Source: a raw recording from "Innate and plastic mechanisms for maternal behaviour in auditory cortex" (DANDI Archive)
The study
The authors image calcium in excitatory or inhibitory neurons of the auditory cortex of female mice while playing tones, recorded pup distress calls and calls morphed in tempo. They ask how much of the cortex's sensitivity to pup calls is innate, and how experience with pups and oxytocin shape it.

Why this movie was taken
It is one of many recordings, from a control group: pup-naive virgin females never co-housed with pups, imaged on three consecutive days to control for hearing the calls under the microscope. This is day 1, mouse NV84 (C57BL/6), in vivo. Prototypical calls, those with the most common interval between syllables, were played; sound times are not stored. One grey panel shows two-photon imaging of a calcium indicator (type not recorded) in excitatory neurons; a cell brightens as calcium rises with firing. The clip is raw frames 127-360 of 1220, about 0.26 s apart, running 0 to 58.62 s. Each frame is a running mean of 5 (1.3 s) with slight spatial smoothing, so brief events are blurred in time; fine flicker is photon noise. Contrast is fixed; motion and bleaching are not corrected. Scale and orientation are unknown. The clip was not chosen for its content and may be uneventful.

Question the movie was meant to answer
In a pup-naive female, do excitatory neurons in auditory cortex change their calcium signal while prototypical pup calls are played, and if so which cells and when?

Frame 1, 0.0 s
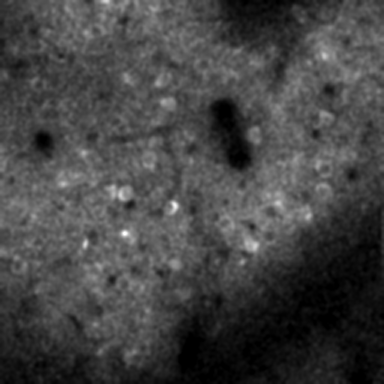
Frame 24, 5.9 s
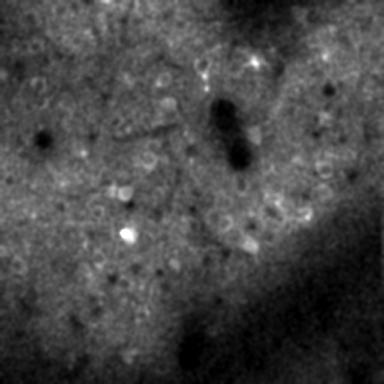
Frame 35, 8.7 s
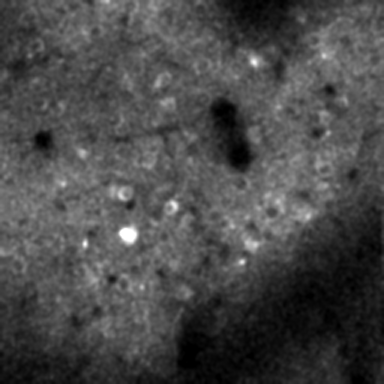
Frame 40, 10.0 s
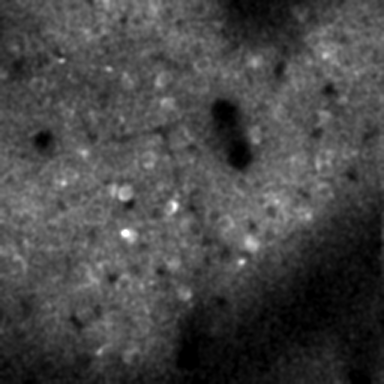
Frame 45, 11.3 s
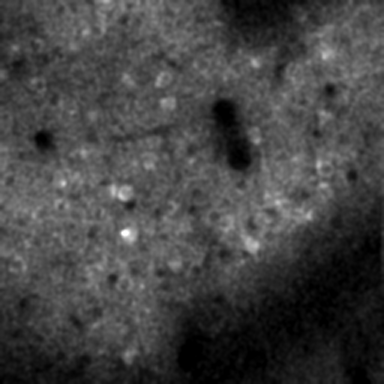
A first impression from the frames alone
One small ensemble reactivates on an approximately 10 s grid but skips some cycles, with a likely fourth event just before the clip. Frames: the same soma and spot brighten together near 9.3, 30 and 40 s with a brief neuropil rise, but not near 19.5 or 50 s. At 0 s the ringed soma is already fading and the flank spot is faintly visible; both are gone by 1.5 s. Later events decay in about a second, so this looks like the tail of an event near -0.8 s, where a 10.2 s grid would place one. Inference: a scheduled sound driving the cells on about four of six cycles fits, but so would a slow spontaneous rhythm. Unreliable, ensemble-wide responding in a pup-naive female would bear on whether call sensitivity precedes experience.

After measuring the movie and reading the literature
Six spots in naive cortex follow one timetable
In one female mouse with no pup experience, 6 of 31 active spots in auditory cortex light up only at moments on a 10.24-second timetable, which neuropil in one other mouse's sound recording also follows, so they are probably answering the played sounds, though sound times are missing and why they skip two of six turns is untested.

Two decisive tests could not be run: sound times are not stored, and only 234 of 1220 frames are available. That sound drives these cells is inferred.

What is seen is what the reader described. In a female that had never lived with pups, a ringed soma brightens at 9.2, 30.0 and 40.2 s and is fading as the clip opens. A flank spot joins each time; a lower soma joins clearly at 9 and 40 s but only weakly at 30 s. Lower-left neuropil rises with them, and none of these respond near 19.5 or 50 s. Of 31 active spots, 6 have two or more events all in one narrow phase of a 40-frame (10.24 s) cycle. Real lateral movement elsewhere in the clip did not light them, although one of ten static controls stepped at two events, so a small focus change remains possible.

The period is supported by neuropil autocorrelation at one, two and three cycles (p 0.0003). In one other mouse, hearing sweeps, neuropil responded on six of six cycles with almost the same phase counted from raw frames. A spontaneous rhythm need not share that phase. The case has limits. With the period left free, the ring's three peaks alone reach only p 0.05. Pooled over all 31 spots, events do not favour the grid: an unrelated off-grid window catches 15 spots against 12. One block-count test prefers 36-37 frames, and 3 of 5 other movies show little locking. I put sound-evoked responses of this small ensemble at 0.87. Most active spots are not explained by the grid.

The event before the clip is likely: the ring's decay implies a peak about 0.5 s before the start, within two frames of the grid, but the other two tails fit poorly, and the peak was not seen.

Why two cycles are skipped is untested. The reader read it as unreliable responding. The session name lists three calls, and yes, yes, no, yes, yes, no would fit calls in rotation. Fine maps of cycles three apart are the most alike, but they are also the strongest responses, coarse maps do not separate them, one in five such patterns would fit, and no other movie supports it. I give it 0.35.

Averaging blurs the timing but cannot create the recurrence; the short excerpt limits it to six cycles. The nearest work opened, PMC11538960, shows sparse cells responding to some vocal syllables in inexperienced juvenile mice. The source abstract already reports naive sensitivity to prototypical calls; its paper could not be opened. What is left as new is modest: a stimulus clock recovered from pixels in this movie and one other, and a test, sorting full-length traces by trial number modulo three.

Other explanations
1) Unreliable responding (the reader's reading of the skips), about 0.4: auditory cortex is variable across repeats (PMC12685297), and in the sweep movie single ROIs also varied on 6 cycles (4.8, 5.9, 3.5, 4.4, 0.7, 1.0). Against: ring, spot, lower soma and neuropil all fail on the same 2 of 5 whole cycles.
2) Slow spontaneous rhythm, about 0.07: permitted by the free-period p of 0.05 on the ring alone; opposed by the neuropil period test and shared phase with the sweep mouse.
3) Movement or focus change locked to sound as the whole cause, about 0.05. Against: the 10 frames with real shift above 1 px (frames 170-179) did not light the ensemble (largest z 1.0, 0.2, -0.1), and 9 of 10 static cells and vessels do not step at the events. For: one static soma (124,282) steps by 3.0 and 2.8 at 9 and 40 s, and background correlation drops at the three events (z -10, -6, -6). A sub-plane focus change is not excluded.
4) Global state suppressing two cycles, about 0.15 for the skips: other cells are active at 19.5 and 50 s, so the field is not silent.

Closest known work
Nearest opened: PMC11538960 (passages read), two-photon imaging of mouse auditory cortex, 10 repeats per stimulus, sparse cells responding to one, two or more of five ultrasonic syllables, scored by Schiavo's method. Same: sparse vocal responses in inexperienced animals. Differs: anesthetized juveniles, adult male calls. PMC12685297 (passages read): repeats of one tone activate differing ensembles; differs in stimulus and aim. PMC5830453 (passages read): ultrasound-responsive neurons in naive females and mothers; Fos tagging and patch recording. PMC13321355 (passages read): pup-call responses in naive and experienced females; no comparable ensemble in the passages read. PMC8387235 (search passages only): cites the source, nothing on this. PMC3403242 (abstract only): call discrimination by putative excitatory cells. Left as new: only the 40-frame clock recovered from pixels, and the shared skipping of two cycles in one mouse.

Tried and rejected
Averaging and excerpting: the 5-frame mean blurs each event by up to 1.3 s and shifts apparent onset about 2 frames early, but cannot make recurrence at 40 frames; 1.1 px smoothing cannot link distant ROIs; no projection was used. The 234-frame excerpt gives six cycles only, cuts off the first peak and makes any 3-cycle unprovable. No near-identical consecutive frames: minimum difference 3.3. Lateral shift as cause. Active-block count: preferred period 36-37, so not support. Pooled ROI census: did not single out the grid. Grid-locked ROIs with two or more hits: main 3, null mean 0.19, maximum 1; sweep 2, null maximum 1; others 0, 0, 1, 1 with null maxima 0, 1, 0, 2. A check left three ROIs without traces; redone in a check.

